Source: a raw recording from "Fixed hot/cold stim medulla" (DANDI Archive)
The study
The authors image live larval zebrafish while the water flowing past them is warmed and cooled, and ask how neurons of the medulla represent hot and cold.

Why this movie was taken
It is one of many planes recorded one after another, each during its own run of about the same 18 min temperature sequence, to sample hindbrain neurons in depth. It was not chosen for what it shows. Fish 88, 6 days old, nac -/-; Elavl3-H2B:GCaMP6s, plane index 7; the field can include neighbouring regions. The indicator is in neuronal nuclei: each small spot is a nucleus, brighter when its neuron is active. One grey panel, 171 frames, each a 6.3 s average (15 raw frames), 0-1068 s; 0.893 µm per pixel. Approximate water temperature: 24.6 °C at first; 18.5 at 77 s; 25.1 at 102 s; 30.5 at 160 s; 33.3 at 215 s; near 32 at 247-318 s; near 18 at 410-497 s; near 25 at 542-627 s; near 32 at 660-734 s; 25.5 at 806 s; near 18 at 924-970 s; near 29 at 1007-1022 s; 25.1 at 1052 s; 29.9 at the end. Averaging hides fast events; no motion or bleaching correction; focus can drift; fixed contrast; orientation uncertain.

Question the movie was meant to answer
Does the brightness of any nuclei change with water temperature or its direction of change, and if so, which nuclei, where and when?

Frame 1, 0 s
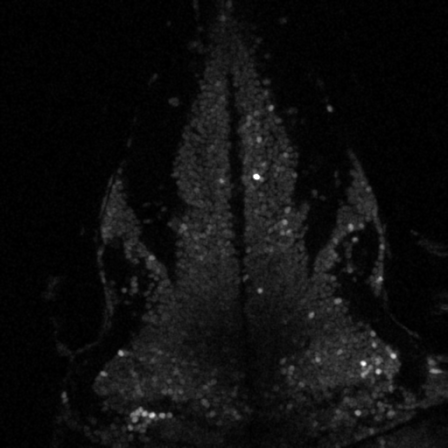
The system is the hindbrain of a 6-day-old zebrafish, where two slabs of densely packed neuronal nuclei flank a dark midline and taper, probably caudally, toward the spinal cord. The broad end probably approaches the cerebellum, while the lateral wings curving around dark, nucleus-poor spaces could be dorsal hindbrain margin or neighbouring tissue.

In larval zebrafish generally, trigeminal and other somatosensory neurons carry skin temperature into the hindbrain, where some cells follow temperature level and others its rate of change, helping to drive swimming and turning. When a neuron fires, calcium enters and reaches the nucleus, where GCaMP6s brightens and then fades over seconds, so each nucleus gives a slow record of its cell's activity. The coming warm and cool steps will test which cells follow heat, cold, or the transitions between them.

At 24.6 °C most nuclei are uniformly dim, consistent with low activity. A few stand out: one very bright nucleus beside the midline in the mid-medulla, scattered cells on the same side, a cluster near that side's broad lateral corner, and a row at the opposite broad end. These neurons may be tonically active, or simply rich in indicator or unhealthy; only changes over time can separate these. The sides are unevenly lit, possibly from a slight tilt.

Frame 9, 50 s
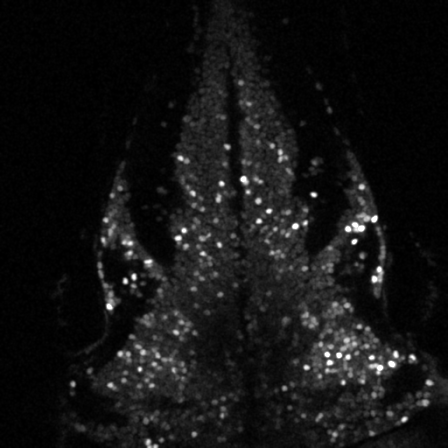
Neurons across the hindbrain become active together as the water probably cools toward the 18.5 °C reached at 77 s. In a nearly steady plane after 25 s, nuclei brighten modestly to 31 s, then sharply by 44 s and further by 50 s. Both sides take part: scattered medullary cells, clusters in the lateral wings, and dense groups in the broad lateral corners, strongest on the side already brighter. Most neighbours, the caudal taper and the medial broad end stay dim, so this is selective recruitment, not a general gain in signal.

Cold-driven trigeminal input probably spreads through sensory and motor circuits here, but swimming, arousal or flow changes could do the same. Nuclear GCaMP6s integrates slowly, so a response to falling temperature cannot yet be separated from one to cold itself.

The plane shifted over the first 20 s, so the initial bright midline nucleus and broad-end row may have left focus; their disappearance cannot test for tonic activity.

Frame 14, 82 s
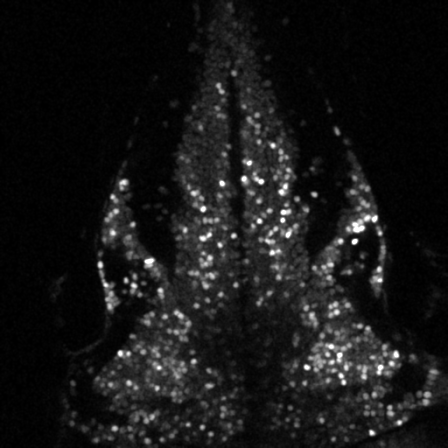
More medullary neurons are recruited as the water reaches its coldest point, so the response grows with continued cooling rather than ending as a brief onset burst. Recruitment is slow to 63 s, then climbs steeply by 69-75 s, near the 18.5 °C minimum. The newcomers form roughly mirror-image longitudinal bands beside the midline in the mid-medulla, with more cells toward the caudal taper and in both broad lateral corners. In larval zebrafish generally, hindbrain neurons lie in such stripes by type (PMC6134141), so cold input may be engaging particular columns. Later cells may need colder water, sit downstream, or simply accumulate nuclear calcium slowly.

The early responders diverge: a wing cluster and a paramedian nucleus stay bright, while a lateral-edge pair and several corner cells dim by 82 s. That could mean adaptation or the start of rewarming, but a small plane shift at 82 s could also swap cells. Most nuclei between the active cells stay dim, which argues against a general signal increase; the quiet medial broad end is a weaker test, because its resting signal is less than half that of the medulla.

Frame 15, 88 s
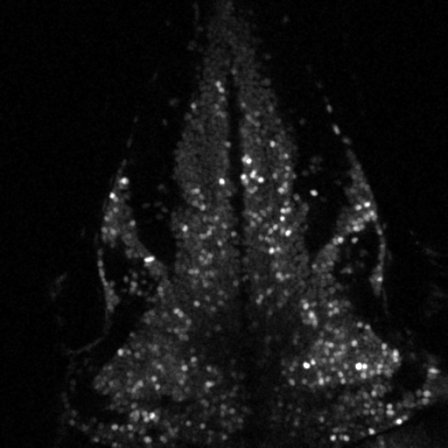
Much of the cold-recruited population is switching off as the water rewarms from its 77 s minimum toward 25.1 °C at 102 s. In a single 6 s step the medullary bands dim on both sides, most completely on the side that was weaker at the start, and the wing cluster that had stayed bright also fades. Many of these nuclei are still recognisable in place at lower brightness, so reduced firing explains their fading better than loss from focus, although the tissue shifts slightly. The quick fall fits cells driven by cooling or by the coldest water, but the two cannot be told apart yet.

Other neurons persist: a paramedian group and part of the lateral band on the brighter side, and a wing pair opposite. A few brighten against the trend, including a pair in the brighter side's lateral corner, two cells at the broad-end margin and two near the wing's outer edge. These may be warming-responsive, released from inhibition, or linked to swimming; the next warming steps will test this.

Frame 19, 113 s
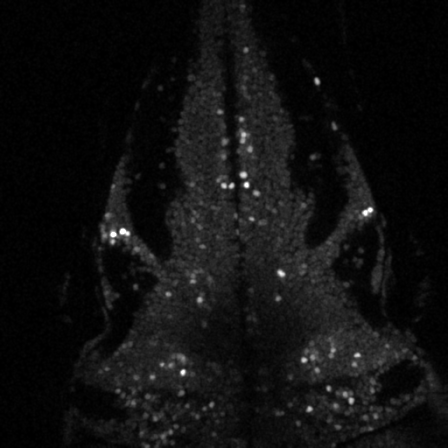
As the water reaches 25.1 °C at 102 s and the warming stops, the hindbrain trades its broad cold-period activity for a sparse set of mostly bilateral neurons. The scattered medullary population dims at 94 s and is largely quiet by 101 s. Its densely packed nuclei remain visible but dim, so falling activity probably explains most of this, since a focus change alone would bring other active cells into view.

A compact wing cluster, moderately bright at 94 s while the water was still warming, becomes intense by 101 s and stays so to 113 s; a smaller group in the opposite wing strengthens by 107-113 s. Paramedian neurons flanking the midline persist, and four of them, grouped across the midline, become prominent by 113 s. Roughly mirror-image pairs stand out farther toward the broad end. The wing cells could be driven by the warming just ended, or rebound as cold inhibition lifts; slow nuclear calcium would carry either response past the end of the ramp.

The hindbrain slides about 3 µm along the body axis during this rewarming and its outline changes, so single-cell identities are insecure, especially at the broad end. Of the corner pair suspected of responding to warming at 88 s, one cell soon faded, weakening that idea.

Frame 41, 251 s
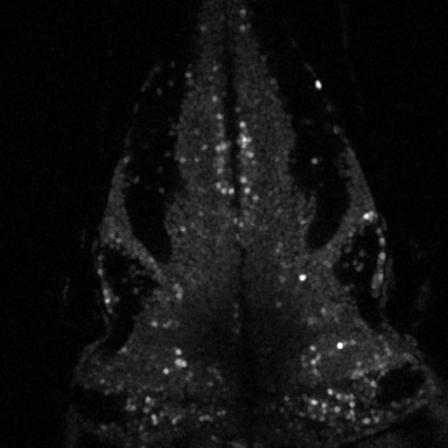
The hindbrain answers an uneven warming with several small groups rather than one warm population. The four paramedian nuclei stay bright at 24-25 °C to 138 s, then dim in place by 157-170 s as the water passes 28-30 °C, while caudal neighbours in the same two columns stay active. The columns therefore probably mix cells preferring neutral and warm water.

The brighter side's wing pair goes dark at 138 s after the water eases to 24.0 °C, is bright at 157-170 s on warming to 30.5 °C, dims by 188-201 s as it slips to 28.5 °C, and returns by 207-214 s on the climb to 33.3 °C, as warming-driven cells would. The opposite wing's cluster follows the first two swings but not the last climb. Warming also slides the hindbrain up to 4 µm along its axis, so focus may contribute, but the cluster is dark at 220-226 s at nearly the displacement it had when bright at 113 s. An arc of cells in the brighter side's lateral corner lights at 182-201 s, during the slip to 28.5 °C, a small cooling response even in warm water.

Near the heat peak, recruitment broadens suddenly: between 207 and 214 s the number of bright nuclei almost triples, across both columns, scattered medulla and both wings. Much of this has faded by 251 s although the water remains near 32 °C. So abrupt an onset suggests a swim or arousal bout, though a response to peak heat that adapts remains possible.

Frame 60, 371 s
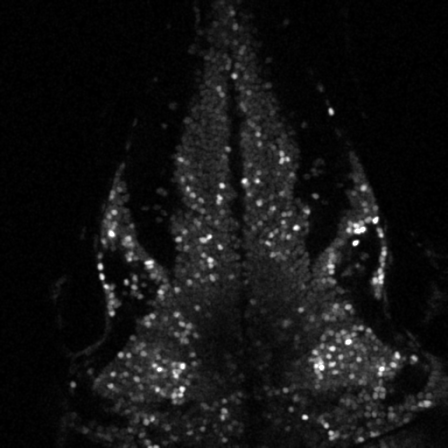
A second cooling, from 318 s, recruits the hindbrain again, repeating the first in its main features. Activity is modest at 333 s. By 352 s compact, nearly mirror-image clusters at the inner edges of the broad lateral corners intensify, with a few cells in one wing. By 371 s many neurons are active in both corners, both wings and scattered through the medulla, while the medial broad end again stays dim. The repeat strengthens the link to cold or cooling, and the coming plateau near 18 °C can separate the two: cells following the change should fade, those following cold should persist.

At 270 s, with water steady near 32 °C, medullary and wing neurons brightened together within a single 6 s average and had mostly faded by 276 s. Such a brief episode suggests swimming or arousal, and makes the same reading more likely for the sudden recruitment at 214 s.

The paramedian columns dim by 333 s and are mostly gone by 352 s, as warm-active cells would be, but the hindbrain is sliding about 2 µm along its axis then, so some may simply have left focus.

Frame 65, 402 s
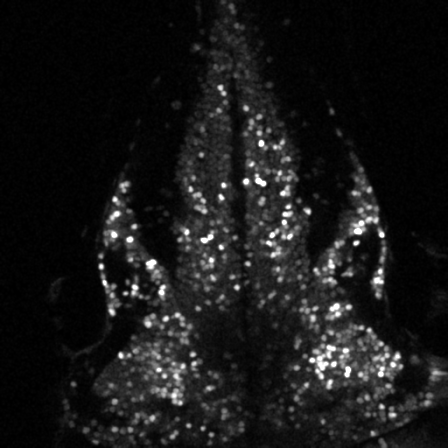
Medullary neurons keep joining the second cold response as the water nears 18 °C, as they did approaching the first minimum. Already active cells in both slabs stay bright while neighbours climb over successive 6 s steps from 383 s. A longitudinal band fills in on one side especially, extending toward the caudal taper by 402 s, and a cell beside the midline and scattered rostral medullary cells emerge at about 390 s. The medial broad end stays dim, so recruitment remains selective.

This build-up outlasts the brief episode at 270 s, favouring sustained cold drive over a single swim bout, though repeated swimming could still contribute. Cells with colder thresholds, recurrent excitation or slow nuclear calcium accumulation could each produce the ramp.

The weaker corner's inner cluster fades from 383 to 396 s and returns abruptly at 402 s. The surrounding tissue hardly moves and its dim nuclei keep their pattern, so these neurons probably do switch off and on: they may answer bouts of swimming or arousal laid over the cold response, rather than the cold itself.

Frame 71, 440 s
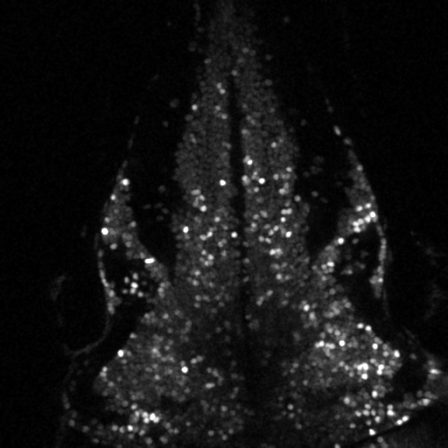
Most of the cold-recruited hindbrain population now relaxes while the water holds near 18 °C, so much of its activity behaves as if driven by cooling, or by cold with strong adaptation. Activity peaks at about 408-415 s, as the plateau begins, then medullary cells in both slabs dim over successive steps to 440 s. Unlike after the first minimum, no rewarming explains this fade. Slow loss of nuclear calcium may stretch the decline, and waning arousal or swimming could contribute.

A smaller set persists: scattered mid-medullary and paramedian cells, one wing's cluster and the outer part of the neighbouring lateral corner. These could carry sustained cold, though the plateau is still young. A cell in the opposite corner and a group at that side's broad-end margin stand out more by the end, possibly as late responders.

The inner corner clusters surge at 402-415 s and drop at 421 s while the surrounding tissue keeps its pattern, so they probably fire briefly on their own schedule. The medullary fade is slower and smoother, and most of its bright nuclei stay recognisable in place, which focus alone would not give.

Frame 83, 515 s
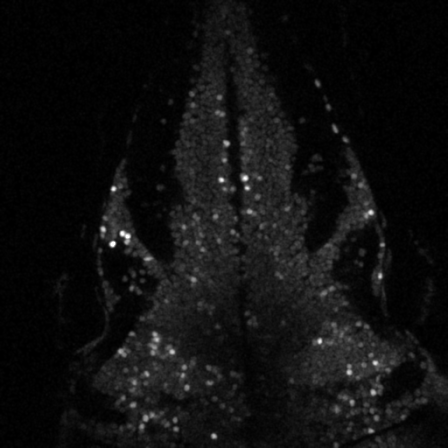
The cold-recruited population is sustained through the 18 °C plateau at reduced strength, then largely shuts down as rewarming probably begins. Medullary activity briefly rebounds at 465 s, along with inner-corner clusters on both sides, then declines from 477 to 503 s and falls sharply by 515 s, emptying much of the medulla and the brighter corner. The packed nuclei remain visible but dim, favouring reduced firing, despite a small late plane shift. The 440 s fade therefore overstated adaptation: many neurons probably mix a cooling response with continuing cold drive. The rebound in steady cold suggests swimming or arousal.

At 515 s, a compact cluster in the weaker side's wing brightens as its neighbours quieten, resembling the first rewarming. This favours rising temperature or release from cold inhibition over warmth itself, although nearby cells also flashed at 452 s.

Paramedian cells stay bright from at least 477 s, before rewarming, weakening the idea that these columns are simply warm-active; tonic activity remains possible.

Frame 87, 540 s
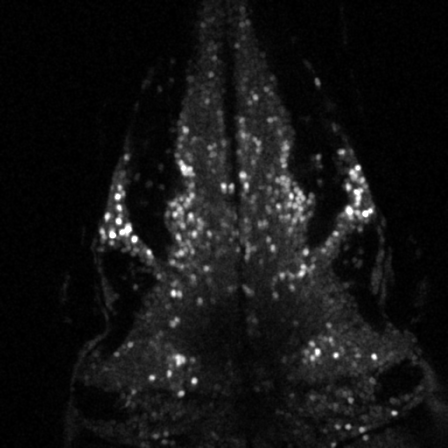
The hindbrain first finishes quieting as the water rewarms toward 25 °C, then erupts into broad, bilateral activity. Through 528 s the lateral corners fade further and the weaker side's wing cluster keeps brightening, supporting its link to rising temperature or release from cold. The hindbrain slides about 2 µm along its axis over the same interval, so focus may add to the change, but the cluster was already lit at 515 s, early in the slide. Wing and lateral medullary cells brighten modestly at 534 s. By 540 s, mirror-image groups along both medullary margins, both wings and the inner corner clusters are bright, while the medial broad end stays dim.

Such sudden, symmetric recruitment, absent as the first rewarming reached 25 °C, suggests a swim, struggle or arousal bout, perhaps provoked by warming; a delayed warming response remains possible. Paramedian nuclei smear at 534 s and the medullary outline changes by 540 s, so movement probably shifted the plane and exposed some different cells. The inner corner clusters now light near 25 °C, weakening a cold-specific reading: behaviour and focal depth may both govern when they appear.

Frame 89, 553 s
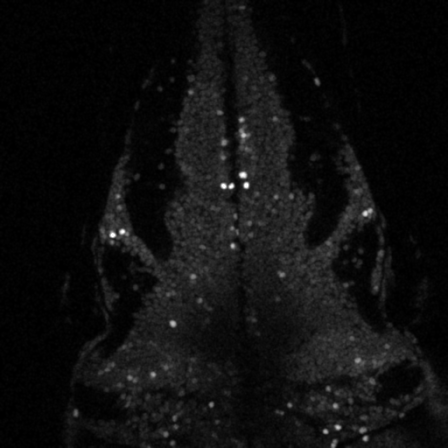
The hindbrain's bilateral burst shuts down within about 13 s while the water holds near 25 °C. Medullary margins, both wings and the inner corner clusters are already much dimmer at 547 s, and by 553 s nearly all are silent. The packed nuclei remain in place and sharply resolved, so a fall in firing explains this better than lost focus. One brief, synchronous discharge followed by nuclear GCaMP6s decay would produce this time course. That favours a swim, struggle or arousal bout over a warmth response, although a response to rising temperature could also end as the water stabilises.

Each wing keeps only a small bright pair, so the cells previously linked to warming may be shrinking to a tonic core. Four paramedian nuclei stay bright throughout, and others in the same columns stand out by 553 s. Their independence from the burst strengthens the idea of tonic activity, though high indicator content remains possible. The newly prominent column cells could be coming into better focus, or becoming active after the bout.

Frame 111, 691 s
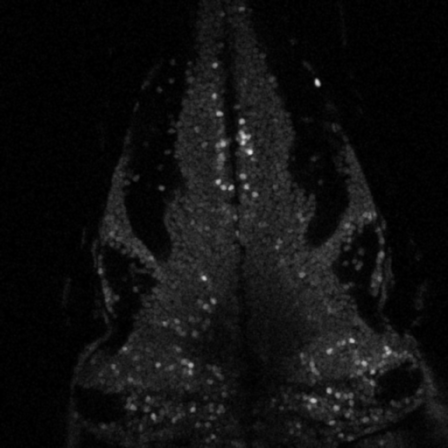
Renewed warming recruits a brief bilateral response at the end of its ramp, then a different set of neurons. Through the steady 25 °C period the wings stay mostly quiet. By 647 s, as the water climbs past 29 °C, a wing pair on one side is strong and a fainter cluster reappears opposite. At 660 s, on reaching 32 °C, scattered medullary cells and caudal paramedian cells join them in one step. By 691 s the wings and medulla have largely faded although the water is still hot, while more cells light in the broad lateral corners and caudal paramedian columns.

The medullary step resembles the one at 214 s, also as a warming ramp ended, so a phasic warming response or a swim provoked by warming are both possible. The wing pairs quieten in steady 25 °C and return on warming, so they are better read as warming-driven than tonic, though shifts of the tissue track their loss and return.

The four paramedian nuclei, bright until 622 s, dim steadily from 628 to 660 s to roughly half, while caudal neighbours in the same columns brighten. They dimmed the same way at 138-170 s, and they stay dim at 691 s after much of the accompanying 4 µm slide has reversed. Warmth may suppress these four and excite their neighbours, although focus cannot be excluded. Corner cells may carry sustained heat, or simply respond late.

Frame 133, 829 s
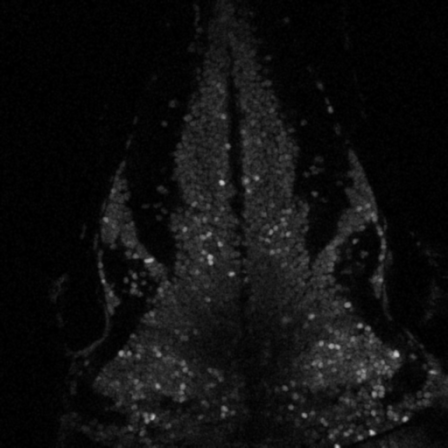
Neurons across the hindbrain answer the drop from hot to neutral water, from 734 s, so cooling can recruit them without the water becoming cold. Near 32 °C, through 735 s, the caudal paramedian columns and inner corner clusters are active and the medulla is fairly quiet. At 741 s, as cooling starts, both wings and both medullary slabs brighten together within one 6 s average and subside by 748 s, like the burst at 270 s; that suggests a swim or arousal bout. A slower recruitment follows: by 760 s the inner corner clusters strengthen, and scattered medullary cells and parts of the wings join. Activity peaks at 804 s, near 25.5 °C, with medullary cells in loose longitudinal bands and one corner most active, then is much weaker by 829 s. The medial broad end stays dim. The gradual build-up fits thermal drive, although the last step at 804 s could again be behavioural.

The peak involves fewer than half as many bright nuclei as either cold peak, although the water fell almost as fast. Falling temperature therefore contributes, but cold itself probably adds drive.

The paramedian columns dim at 760 s and are sparse by 785 s, repeating their loss during the earlier cooling and supporting a warm signal; changing tissue outlines mean that focus shares the blame. Corner cells intensify on cooling, which weakens a sustained-heat reading for that group as a whole.

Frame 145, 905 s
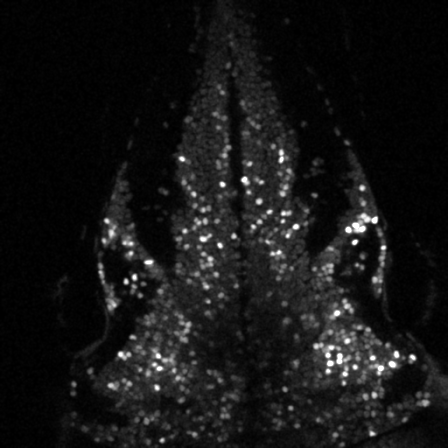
A third cooling recruits the hindbrain as the water falls from neutral toward 18 °C, and neurons join in stages. The earlier response first finishes fading by 854 s, consistent with adaptation or calcium decay. The brighter side's lateral corner then lights at 867 s, within seconds of the fall beginning, its wing cluster at 880 s, and medullary bands and the opposite wing strengthen through 892-905 s. Nuclei in the space beside the weaker side's wing, dim but visible at 829 s, brighten in place, and the surrounding dim nuclei keep their pattern, so firing explains the build-up better than focus.

This ordered ramp differs from the sudden 540 s burst and favours thermal drive over one swim bout. The corners may be more sensitive, or receive cold input earlier, though the steps are only one or two averages apart. By 905 s there are already nearly twice as many bright nuclei as at the 804 s peak, with the water falling only slightly faster, so absolute cold probably adds to the drive from falling temperature. The caudal tip and medial broad end stay comparatively dim. A bright paramedian cell on the weaker side persists into the cold, so not all cells in these columns are warm-active.

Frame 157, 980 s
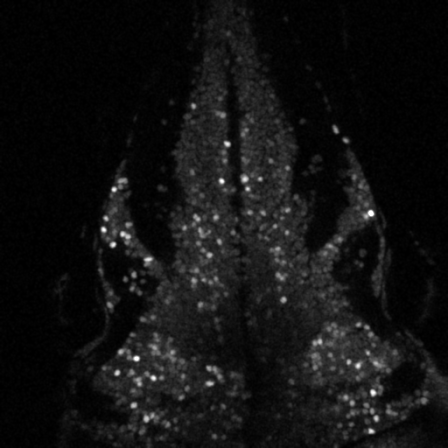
The cold-recruited hindbrain population peaks as the water arrives near 18 °C, then adapts while the cold continues. Both medullary slabs, the brighter side's corner and the string of nuclei along its wing's outer edge intensify to 917-930 s, then dim smoothly through 967 s, with many nuclei still in place. As on the earlier plateau, no rewarming explains this fade, so falling temperature, or cold with strong adaptation, probably drives most of the peak. The fade is incomplete: at 967 s about three times as many nuclei are bright as at 854 s in neutral water, when the tissue sat in nearly the same position, so some cold drive is sustained.

Mid-medullary and paramedian cells persist more dimly. Groups along the broad-end margin peak late, at about 930 s on the weaker side, where they soon weaken, and at about 955 s on the brighter side, where they outlast the medullary fade, echoing the late group at 440 s; they may carry sustained cold or follow slow circuit input.

By 980 s, as rewarming begins, the weaker side's wing brightens while the opposite wing keeps mainly one bright cell. That resembles earlier rewarmings. The tissue has moved less than 1 µm by then, so a plane shift is a weak explanation.

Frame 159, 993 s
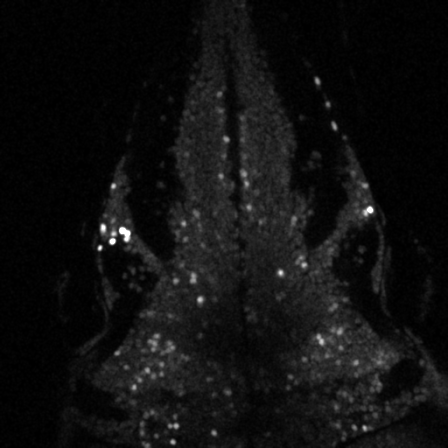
The hindbrain rapidly exchanges its cold-period activity for a compact warming-onset response as the water climbs from 18 °C toward 29 °C. Medullary bands lose most of their active cells by 986 s and quieten further by 993 s. Nuclei beside the weaker side's wing dim in place, so falling activity explains this better than focus, although the hindbrain slides about 3 µm along its axis in these two steps.

Meanwhile that wing's cluster, already visible at 980 s before most of the slide, becomes intense by 986 s and stays so, while its neighbours fade. The same arrangement of five or six nuclei lit on the rewarmings at 101 and 521 s, so this third repetition strengthens the case for a cell group driven by rising temperature or released from cold inhibition. The slide also recurs at each rewarming, however, so position may still help bring these cells into focus. The opposite wing gains little beyond its persistent bright cell.

Broad-end margin groups that outlasted the cold adaptation now weaken, supporting sustained cold drive. The weaker side's inner corner cells brighten at 986 s and dim by 993 s, perhaps a transient warming response or drift. A few rostral medullary cells and dimmer paramedian cells persist.

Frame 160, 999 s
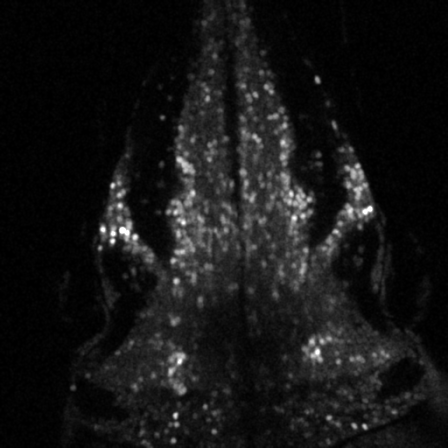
Neurons across the hindbrain erupt into broad bilateral activity as the water probably climbs steeply from 18 toward 29 °C. Within one 6 s step, both medullary margins, scattered cells through both slabs and into the caudal taper, both wings and the inner corner clusters brighten, while the medial broad end stays dim. The pattern closely resembles the 540 s burst, also on rewarming, so rapid warming may provoke a swim, struggle or arousal bout. The first rewarming lacked such a burst, so the trigger would be unreliable, and a direct response to rising temperature remains possible.

Many medullary nuclei are drawn out lengthwise, suggesting the fish moved during this average. The medullary outline changes and several rostral and corner cells vanish, so a plane shift probably exposes some different cells. Both wings keep their general shape yet fill with active nuclei, however, so real firing contributes. The weaker side's wing cluster was active before this burst, supporting a separate warming-onset signal there.

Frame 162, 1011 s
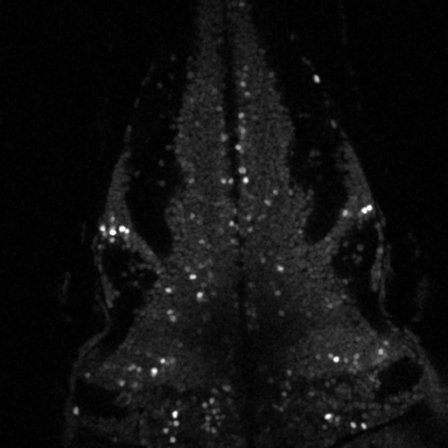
The hindbrain's bilateral burst ends within about 12 s while the water stays warm, near 29 °C, so it does not track temperature level. By 1005 s the caudal taper and wings are dimming, while medullary margins and inner corner clusters stay partly active; by 1011 s most are silent, their packed nuclei still sharply resolved. This repeats the 540-553 s time course, favouring a swim, struggle or arousal bout followed by nuclear calcium decay, although a response to rapid warming could also end as the water levels off.

A compact cluster in one wing and a bright pair in the other persist, separating them from the burst and supporting a more sustained warming-related signal.

Paramedian nuclei line the midline by 1011 s, consistent with warm-active columns returning, but they appear abruptly as the plane shifts, so focus may contribute. Several bright broad-end margin cells also stay active, so sustained cold drive cannot explain that whole group.

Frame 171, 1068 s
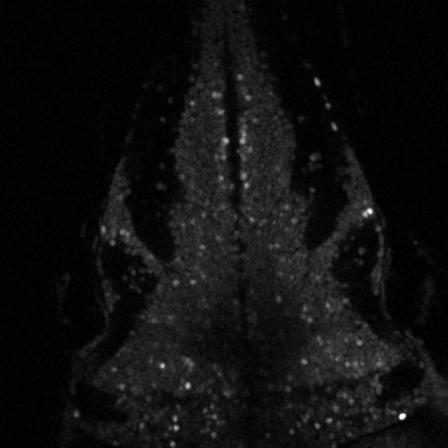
Hindbrain neurons follow a brief drop from about 29 to 25 °C and the return to about 30 °C with small local groups, not broad recruitment. The brighter side's wing pair stays strong to 1018 s, is lost by 1043 s as the water cools, and returns at 1068 s in the warmth, as warm- or warming-driven cells would. The opposite wing's cluster collapses by 1030 s and only partly recovers, while shifts in tissue outline show that focus contributes to both.

During the cooling, a compact group in the brighter side's lateral corner lights by 1043 s, keeps one strong cell to 1055 s and fades by 1068 s, resembling a small cooling response. Most of the medulla stays quiet, unlike at 804 s, perhaps because this drop is smaller and shorter.

Paramedian columns remain visible throughout, which weakens the simple warm-active reading; slow nuclear decay or tonic activity could explain their persistence. Across the movie, temperature-linked population changes recur, but drift and possible swimming leave single-cell tuning uncertain.

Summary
In larval zebrafish generally, skin thermosensory signals reach hindbrain circuits that help drive swimming and turning. Here GCaMP6s in neuronal nuclei reports that activity slowly. From a quiet start, each large cooling recruited neurons on both sides: lateral corners, wings and medullary bands brightened by 50-75 s, 352-415 s and 867-930 s, raising the number of bright nuclei from about 40-60 to 270-360. Much of this faded during the two cold plateaus, with a rebound at 465 s, and collapsed on rewarming (88-101 s, 503-515 s, 980-993 s). A drop from hot to neutral water recruited fewer than half as many, peaking at 804 s.

As the medulla quietened, a wing cluster brightened at each rewarming from cold (101, 521 and 986 s), and a pair in the opposite wing rose and fell with the smaller warm swings (157, 214, 647 and 1068 s). Sudden bilateral bursts at 540 and 999 s ended within about 13 s, and weaker ones came at 214, 270 and 741 s, suggesting swimming, struggling or arousal.

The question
Yes for populations, less surely for single nuclei. About half of the detected nuclei were brighter when the water was colder, against about 2 % if the temperature record is shifted in time. Cooling neurons in the corners, wings and medullary bands are the clearest case (75, 408-415 and 917-930 s; 905 s above), and two neighbouring planes of this fish repeat it. Their fade in steady cold and the 804 s response show that falling temperature matters; activity left late in the plateaus, two to three times that in neutral water with the tissue in nearly the same position, shows that cold itself also matters. The wing cluster and wing pair favour warming. Paramedian columns are mixed: some cells favour warmth (251 s above), four favour about 25 °C, and some stay bright in cold.

The main caution is that the hindbrain slides up to about 6 µm along its axis in step with the recent rate of temperature change, and its focal depth shifts too, so a change of position can imitate a response to changing temperature. Six-second averages and unrecorded behaviour add to this.

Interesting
1. The 540 and 999 s bursts lit similar mirror-image groups along the medullary margins and in both wings, during or just after rewarming. Other planes of this fish also burst near 999-1005 s, and one near 534-540 s, but bursts came in steady heat (270 s), at the start of cooling (741 s) and, in one other plane, in steady cold. Warming may raise the chance of a motor or arousal event rather than command it. I am fairly confident in the recurrence, not in its cause. Tail recording during faster imaging, with and without paralysis, would separate movement from thermal drive.

2. Four paramedian nuclei, bright near 24-25 °C, dimmed in place on two warmings (138-170 s and 628-660 s), while caudal neighbours in the same columns were active in the heat. Neighbouring cells may have opposite thermal tuning, perhaps through inhibition. Confidence is low to moderate, because focus shifts at the same times. Volumetric, motion-corrected imaging with transmitter markers could test this.

3. The third cooling recruited the brighter side's corner at 867 s, its wing at 880 s and medullary bands by 892-905 s. This could reflect different thresholds or signal flow between regions. The steps are one or two averages apart, and a neighbouring plane did not keep the order in its first cooling, so confidence is low. Small temperature steps would measure thresholds; silencing the corner would test whether later groups depend on it.

